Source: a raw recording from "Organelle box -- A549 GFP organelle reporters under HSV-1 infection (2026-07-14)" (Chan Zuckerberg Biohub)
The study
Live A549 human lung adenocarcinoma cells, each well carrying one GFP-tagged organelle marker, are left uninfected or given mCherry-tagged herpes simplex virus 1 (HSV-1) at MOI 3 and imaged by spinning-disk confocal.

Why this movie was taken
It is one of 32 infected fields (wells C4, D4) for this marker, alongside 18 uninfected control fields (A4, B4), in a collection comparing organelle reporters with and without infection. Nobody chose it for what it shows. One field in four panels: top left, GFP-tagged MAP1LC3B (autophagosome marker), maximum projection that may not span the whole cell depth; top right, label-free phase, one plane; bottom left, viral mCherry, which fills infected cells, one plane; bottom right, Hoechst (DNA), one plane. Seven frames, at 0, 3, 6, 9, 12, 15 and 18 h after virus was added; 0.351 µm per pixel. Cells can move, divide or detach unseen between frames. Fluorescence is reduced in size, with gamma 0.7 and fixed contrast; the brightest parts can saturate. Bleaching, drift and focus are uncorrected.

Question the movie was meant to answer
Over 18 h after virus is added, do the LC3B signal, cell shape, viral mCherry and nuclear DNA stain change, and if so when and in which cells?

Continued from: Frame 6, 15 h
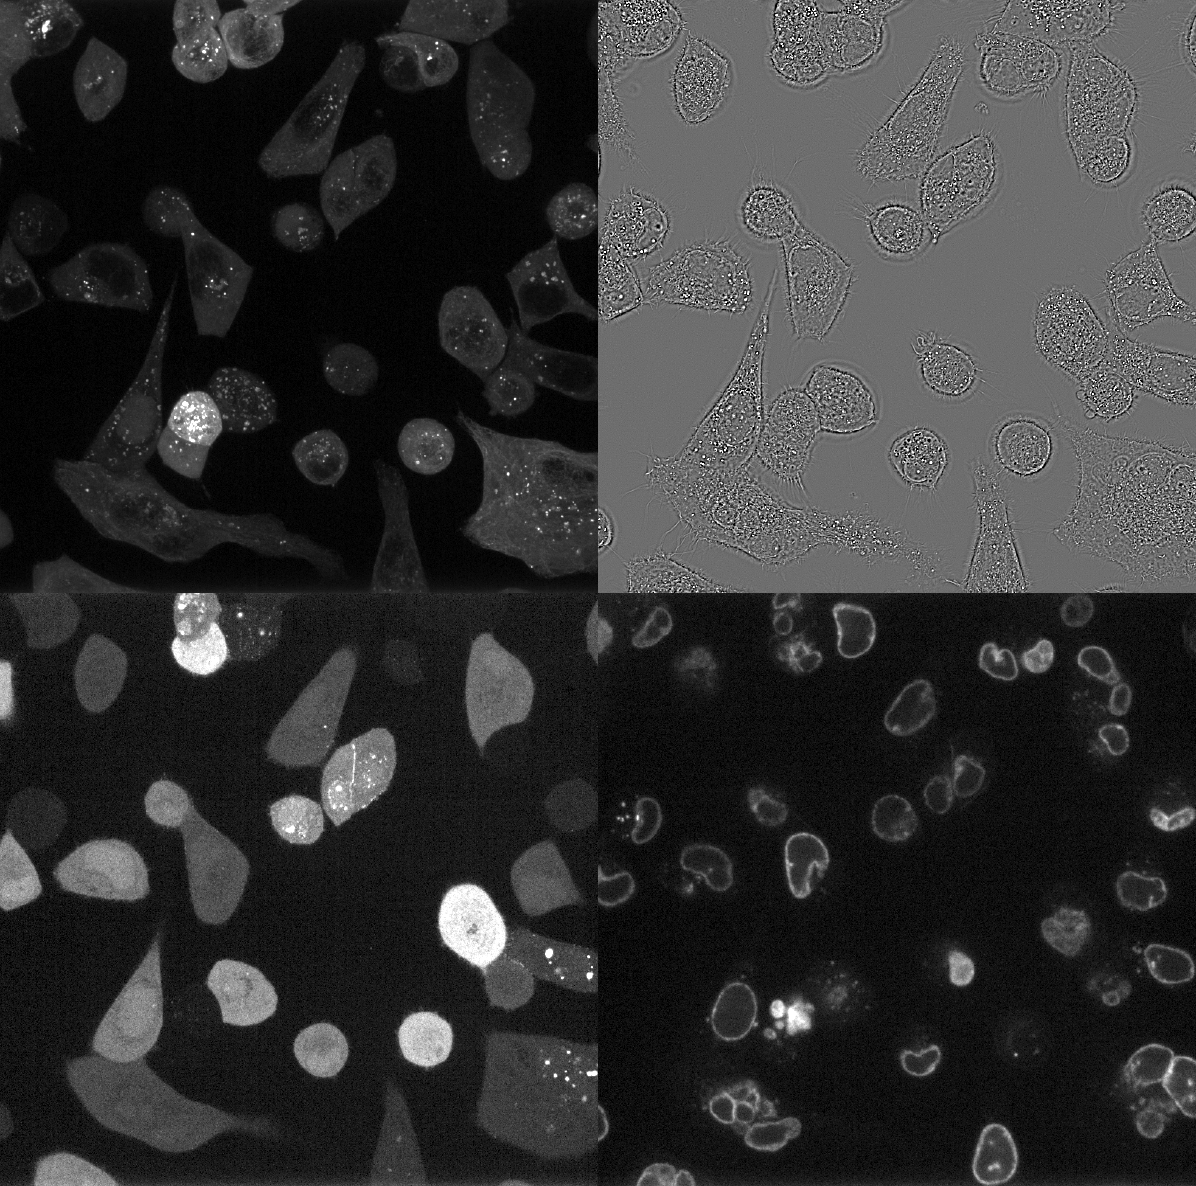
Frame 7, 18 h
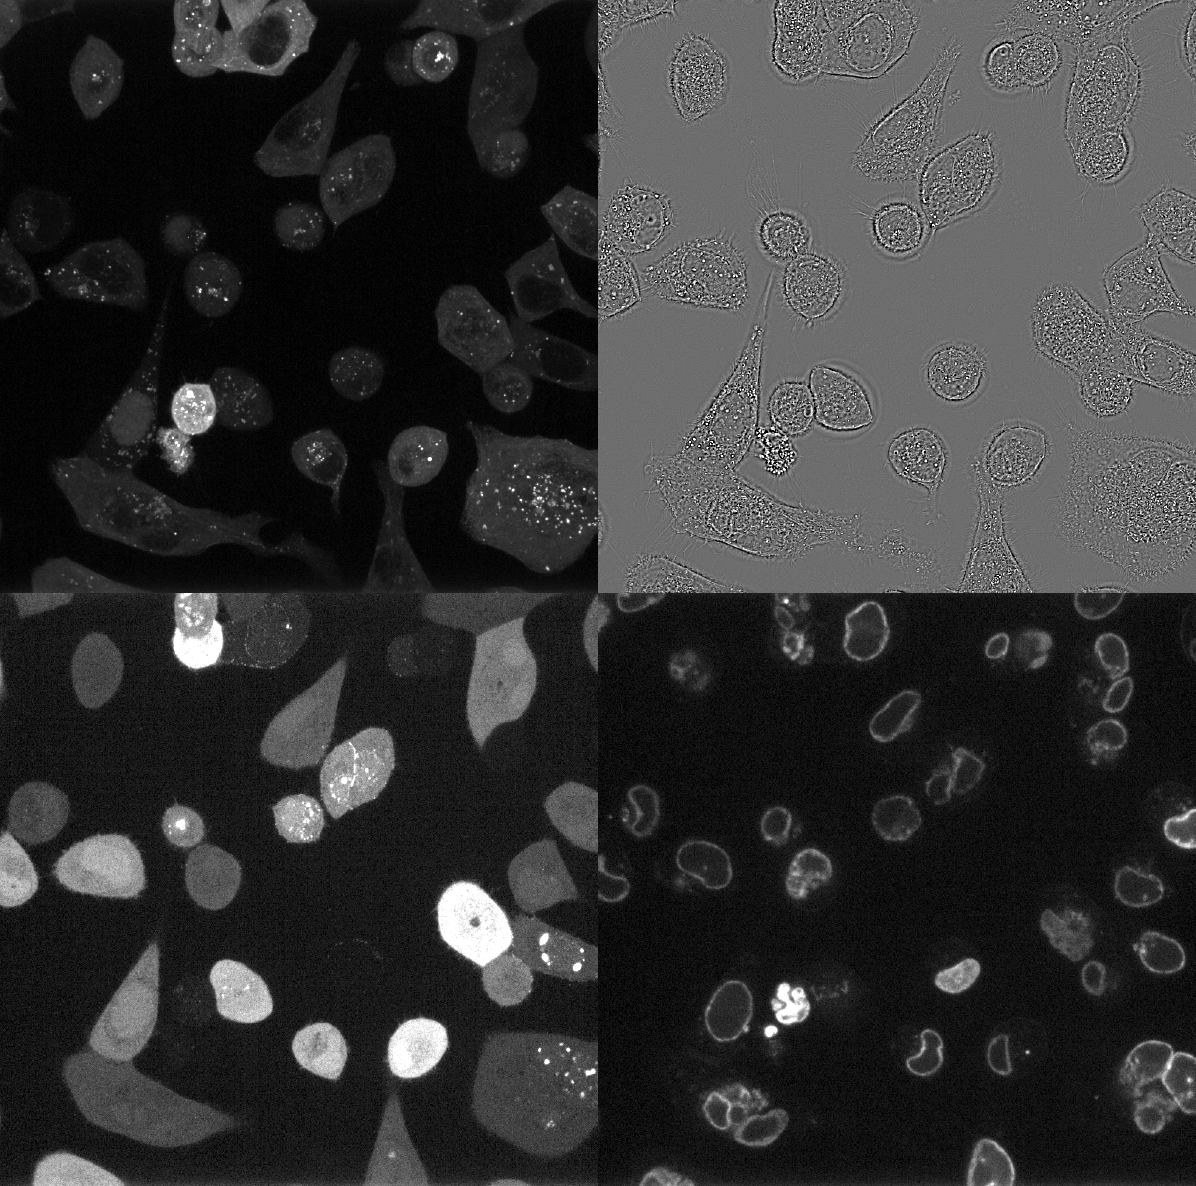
Infected cells keep making viral protein while adhesion fails unevenly. The left-central tapered, mCherry-positive cell contracts to a sphere and its chromatin-rimmed nucleus crumples, though its mCherry stays modest, so reporter level does not set when a cell rounds. Conversely, the lower-right sphere brightens yet partly re-spreads, its outline growing by about a fifth, so infected cells can regain adhesion.

The condensed-DNA cell is almost certainly dying: its DNA forms dense lobes in a shrunken body. The smooth cell pressed against it since 3 h, which held only a tiny nucleus, has collapsed into a granular, LC3B-bright remnant, so two adjoining cells now fail. Apoptosis is plausible. Both show faint mCherry, but the DNA was abnormal at 0 h, so infection cannot be shown as the cause. LC3B brightness may partly reflect shrinkage.

mCherry dots outline the dim top-edge cell and its rimmed nucleus, perhaps particles from its bright neighbour or early virus assembly. The rounded central cell carries only a faint dotted edge and keeps an evenly stained nucleus, consistent with bound virus before expression.

In the triangular cell nuclear LC3B now exceeds cytoplasmic about threefold. In the large multinucleated lower-right cell, bright LC3B puncta increase and cluster, suggesting more autophagosome formation or blocked clearance; elsewhere there is no shared rise. Chromatin rims remain the change most consistently tied to infection.

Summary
HSV-1 expresses its genes in the host nucleus, while the autophagy balance of formation and clearance sets LC3B puncta number. At 0 h no A549 cell shows viral mCherry; at 3 h one is faintly positive and a few cells round. At 6 h a minority express mCherry, and some nuclei carry chromatin rims around dim interiors, probably because viral replication compartments push chromatin outward. By 9 h much of the population expresses the reporter; by 15 h most visible cells do, and chromatin rims are widespread. Meanwhile the cell layer contracts, from about 69% of the field to 49% by 6 h and 35% by 18 h, while two uninfected fields fill to near confluence. Two lower-left cells share mCherry by 9 h and gather their nuclei by 12 h, and two lower-right cells merge between 9 and 12 h, both probably by fusion. Some cells round and others re-spread. LC3B puncta rise, fall or stay mixed from cell to cell, but total LC3B signal falls. One cell that began with abnormally condensed DNA breaks down by 15–18 h with only faint, late mCherry, and its neighbour collapses beside it, so infection cannot be shown to have caused either death.

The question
Largely yes. Viral mCherry is absent at 0 h, barely detectable in one cell at 3 h, present in a minority at 6 h, many at 9 h and most by 15–18 h. DNA stain moves to nuclear rims from 6 h, mainly in reporter-positive cells and not as a comparable shift in the two uninfected fields; the rounded central cell, without diffuse mCherry, keeps an evenly stained nucleus at 18 h. Cell shape changes from 3 h, most steeply between 3 and 6 h, before most cells show reporter; uninfected cells spread instead. Individual rounding is sometimes reversible or occurs without mCherry. LC3B puncta show no shared trend, but total LC3B signal drops to about 44% of its starting value by 18 h, against no net loss in the uninfected fields, so bleaching does not explain it; host shutoff or loss of cells might, and projection of rounded cells exaggerates it.

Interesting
1. The lower-right cell is probably a second syncytium. At 9 h an LC3B-rich, mCherry-negative cell borders an mCherry-positive one; by 12 h both signals run evenly through both. Bright puncta cluster there by 18 h. Fusion might disturb autophagosome clearance. Fairly high confidence in fusion, low in the link. Test with membrane dye, glycoprotein B-null virus and bafilomycin.

2. LC3B shifts into the nucleus of the triangular lower-left cell: nuclear signal is about a quarter of cytoplasmic at 0 h, half at 12 h, 1.7 times at 15 h and three times at 18 h. Similar bright nuclei appear late in single cells of two other infected fields. Other work found no nuclear GFP-LC3B puncta in HSV-1-infected cells and warns of antibody artefacts (PMC12294389), so this diffuse signal may be soluble LC3B retained or admitted by a leaky envelope. High confidence in the shift, low in cause. Compare free GFP.

3. Chromatin reorganization and reporter level separate. The multilobed lower-left cell has clear rims at 6 h with barely detectable mCherry, whereas the brightest oval cell has mottled chromatin at 15–18 h. Reporter level may poorly indicate replication. Moderate confidence; one plane can mislead. Test with ICP8 staining, z-stacks and a polymerase inhibitor.

